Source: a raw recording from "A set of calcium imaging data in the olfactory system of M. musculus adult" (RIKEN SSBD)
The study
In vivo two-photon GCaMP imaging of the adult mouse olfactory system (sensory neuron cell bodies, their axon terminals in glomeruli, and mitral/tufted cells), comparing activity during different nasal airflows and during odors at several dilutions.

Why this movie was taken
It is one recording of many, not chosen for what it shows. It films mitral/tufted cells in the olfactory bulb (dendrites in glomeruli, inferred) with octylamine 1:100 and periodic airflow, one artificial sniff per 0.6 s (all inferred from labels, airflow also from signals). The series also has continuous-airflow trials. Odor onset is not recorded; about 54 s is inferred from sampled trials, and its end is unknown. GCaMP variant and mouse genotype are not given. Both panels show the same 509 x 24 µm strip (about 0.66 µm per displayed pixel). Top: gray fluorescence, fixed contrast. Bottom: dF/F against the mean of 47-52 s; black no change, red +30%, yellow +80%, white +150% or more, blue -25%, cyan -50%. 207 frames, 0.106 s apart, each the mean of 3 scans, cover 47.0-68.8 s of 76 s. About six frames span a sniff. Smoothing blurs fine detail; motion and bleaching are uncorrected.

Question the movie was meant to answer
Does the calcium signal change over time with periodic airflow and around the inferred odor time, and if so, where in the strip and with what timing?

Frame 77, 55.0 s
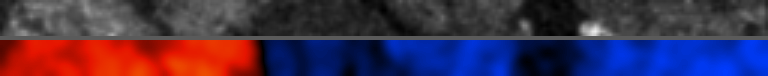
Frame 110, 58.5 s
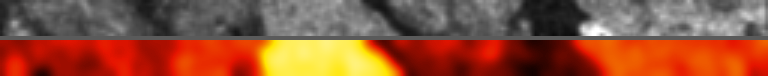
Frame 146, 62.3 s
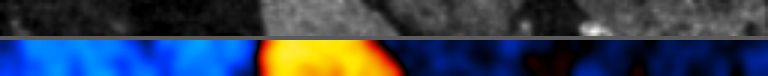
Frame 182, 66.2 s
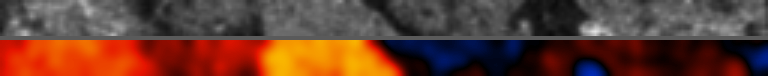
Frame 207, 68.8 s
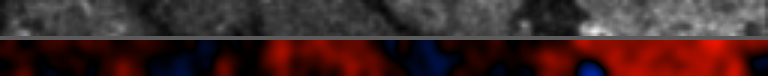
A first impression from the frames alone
The tufts excited first by odor fall far below baseline at its probable end, then escape suppression about 2 s apart. Seen: both territories jump together at 55.0 s and fall together near 61 s to about 20-40% below their mean. The outer one returns by 62.5 s, while the inner one stays 20-35% low and first peaks above its mean near 64.3 s, with a sharp border at 62.6 and 63.2 s. Shared onset but separate release suggests that different processes set excitation and recovery. The inner one borders the still-active central glomerulus, so lateral inhibition is tempting, but it recovers while that plateau is still high, and the territory on the plateau's other side is elevated. Inference: local inhibition or loss of sensory release specific to each glomerulus is more likely than spread from the nearest active neighbour.

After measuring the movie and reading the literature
Neighbouring smell units recover separately after an odor
When a roughly six-second odor ended, two neighbouring patches of a mouse's smell centre dropped far below resting activity in four of four recordings, and with sniff-like airflow (two of two recordings) the outer patch recovered over a second before the inner one, a gap that shrank to between half a second and almost nothing in the two recordings with steady airflow.

Not tested: the cause. No sensory-axon, glutamate or GABA measurement exists here, there is no blank or second odor, and all four movies show one pair of territories in one strip.

Two adjacent territories, outer A and inner B, probably two glomeruli, respond first to octylamine and fall furthest when it ends. In the main movie both rise at 55.04 s and fall together at about 61 s. The continuous-airflow movies mark the odor's end: their 0.6 s odor-locked pulses stop then. The joint undershoot occurs in 4 of 4 movies, reaching -58% in A and -77% in B in the main one, against pre-odor fluctuations of a few percent.

With periodic airflow B lags A at half recovery by 1.50 and 1.27 s (2 of 2), with A earlier in every column pair. With continuous airflow the lag is 0.54 s in one trial and only 0.12 s in the other, where A leads in just 59% of pairs and B is level in the top rows. So the order is clear in 3 of 4 and the one-to-two-second gap belongs to periodic airflow. The return is graded over several sniffs, not an escape.

Sniff-following also shrinks, to 13-38% of its pre-odor size in A and 17-18% in B, and returns sooner in A. C and D keep their rhythm, so sniffing continued. Against reading too much into this: in B the swing follows the mean, and E's swing also halves with little undershoot.

Spread from the active central glomerulus fits poorly: B recovers while C is still high, D is raised, and B's C-facing half reaches baseline earlier. Spilled light has the wrong sign.

Processing: each frame averages three scans, the dF/F panel is blurred and the movie is an excerpt. The measurements use the gray panel; the periodic gap is many frames long, survives two smoothing methods, appears in both row halves and is not set by offset. Averaging could create or erase the 0.12 s gap. Recovery after 68.8 s is unseen.

Reduced excitatory drive is favoured by inference, since suppressed mitral/tufted calcium usually comes with suppressed glutamate (PMC8059884); inhibition or afterhyperpolarisation within each module would look the same. Separate causes for onset and recovery are only partly supported: lag loosely follows how much more B was excited than A (r = 0.81, n = 4, confounded with airflow, and reversed between the two periodic trials). Yet E and C respond strongly with little or no undershoot.

Post-odor suppression is familiar. What remains new after the nearest paper opened is the different release of two neighbours silenced together. The probable source paper could not be read.

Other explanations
1. Inhibition or afterhyperpolarisation within each M/T module: about 30%. Follows strong excitation, respects borders; not separable here.
2. Same process in both, lag set by prior excitation (overlaps the others; about 45% as the reason for the lag). For: lag follows the B/A odor-response ratio (1.58, 1.95, 1.12, 1.12; r = 0.81, n = 4). Against: ratio is confounded with airflow, the two periodic trials go the wrong way (larger ratio, smaller lag), A's response doubles in continuous flow without consistently deeper undershoot, and E and C respond strongly with little or no undershoot.
3. Inhibition spreading from C: about 5%. B recovers while C is still about +1.9 or more, D beyond C is raised, and B's C-facing half reaches baseline earlier. An unfilmed active glomerulus is not excluded.
4. Artefact: under 2% for the undershoot and the periodic lag; the 0.12 s lag in movie 26 is within measurement uncertainty.
5. A and B parts of one glomerulus: under 5%; a septum divides them.
6. Slow odor clearance: may give C's long tail; predicts lingering excitation, not undershoot.

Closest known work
Nearest opened: PMC8059884 (passages): glutamate and calcium on M/T cells; biphasic excite-suppress glutamate signals in 26 of 748 glomerulus-odor pairs; M/T suppression nearly always with less glutamate. Same: excitation and suppression vary by glomerulus. Left as new: neighbours that share onset and offset but, under periodic airflow, recover from a post-odor undershoot at different times; that study's suppression window ended 0.5 s after offset.
PMC3578271 (passages): OFF, inhibited and rebound responses (resembles D); not post-excitatory silence in M/T tufts.
PMC4585128 (passages): after 30 s odor, odor responses but not nerve-evoked responses stay reduced for minutes; tests a later odor, not ongoing sniff activity.
PMC7378796 (passages): sniff-locking; no odor-offset silencing seen.
PMC6397952 (passages): ON/OFF-like concentration steps.
PMC3610170 (passages): glomerular sniff and offset dynamics; no undershoot in passages.
PMC8474650, PMC4672005 (27), PMC8127944 (30), PMC6597857 (36), PMC13116878 (22), PMC10904487 (35): opened by passages, no match. PMC3761593 (M/T odor afterimage): not available, a close unread lead.

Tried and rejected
Display colours replaced by linearised gray. Motion, saturation, detector offset and spill-over rejected as causes. Fixed 2 s lag rejected (0.12-1.50 s). Order in all four movies narrowed to clear in three, marginal in 26. Sniff swing falling to a tenth narrowed to 13-38% (A) and 17-18% (B). Response size as sole cause rejected. Sniffing stopped rejected: C and D keep the rhythm. Exponential fits discarded because recovery is sigmoid. Not pursued: lasting sniff-phase shift in E and D.

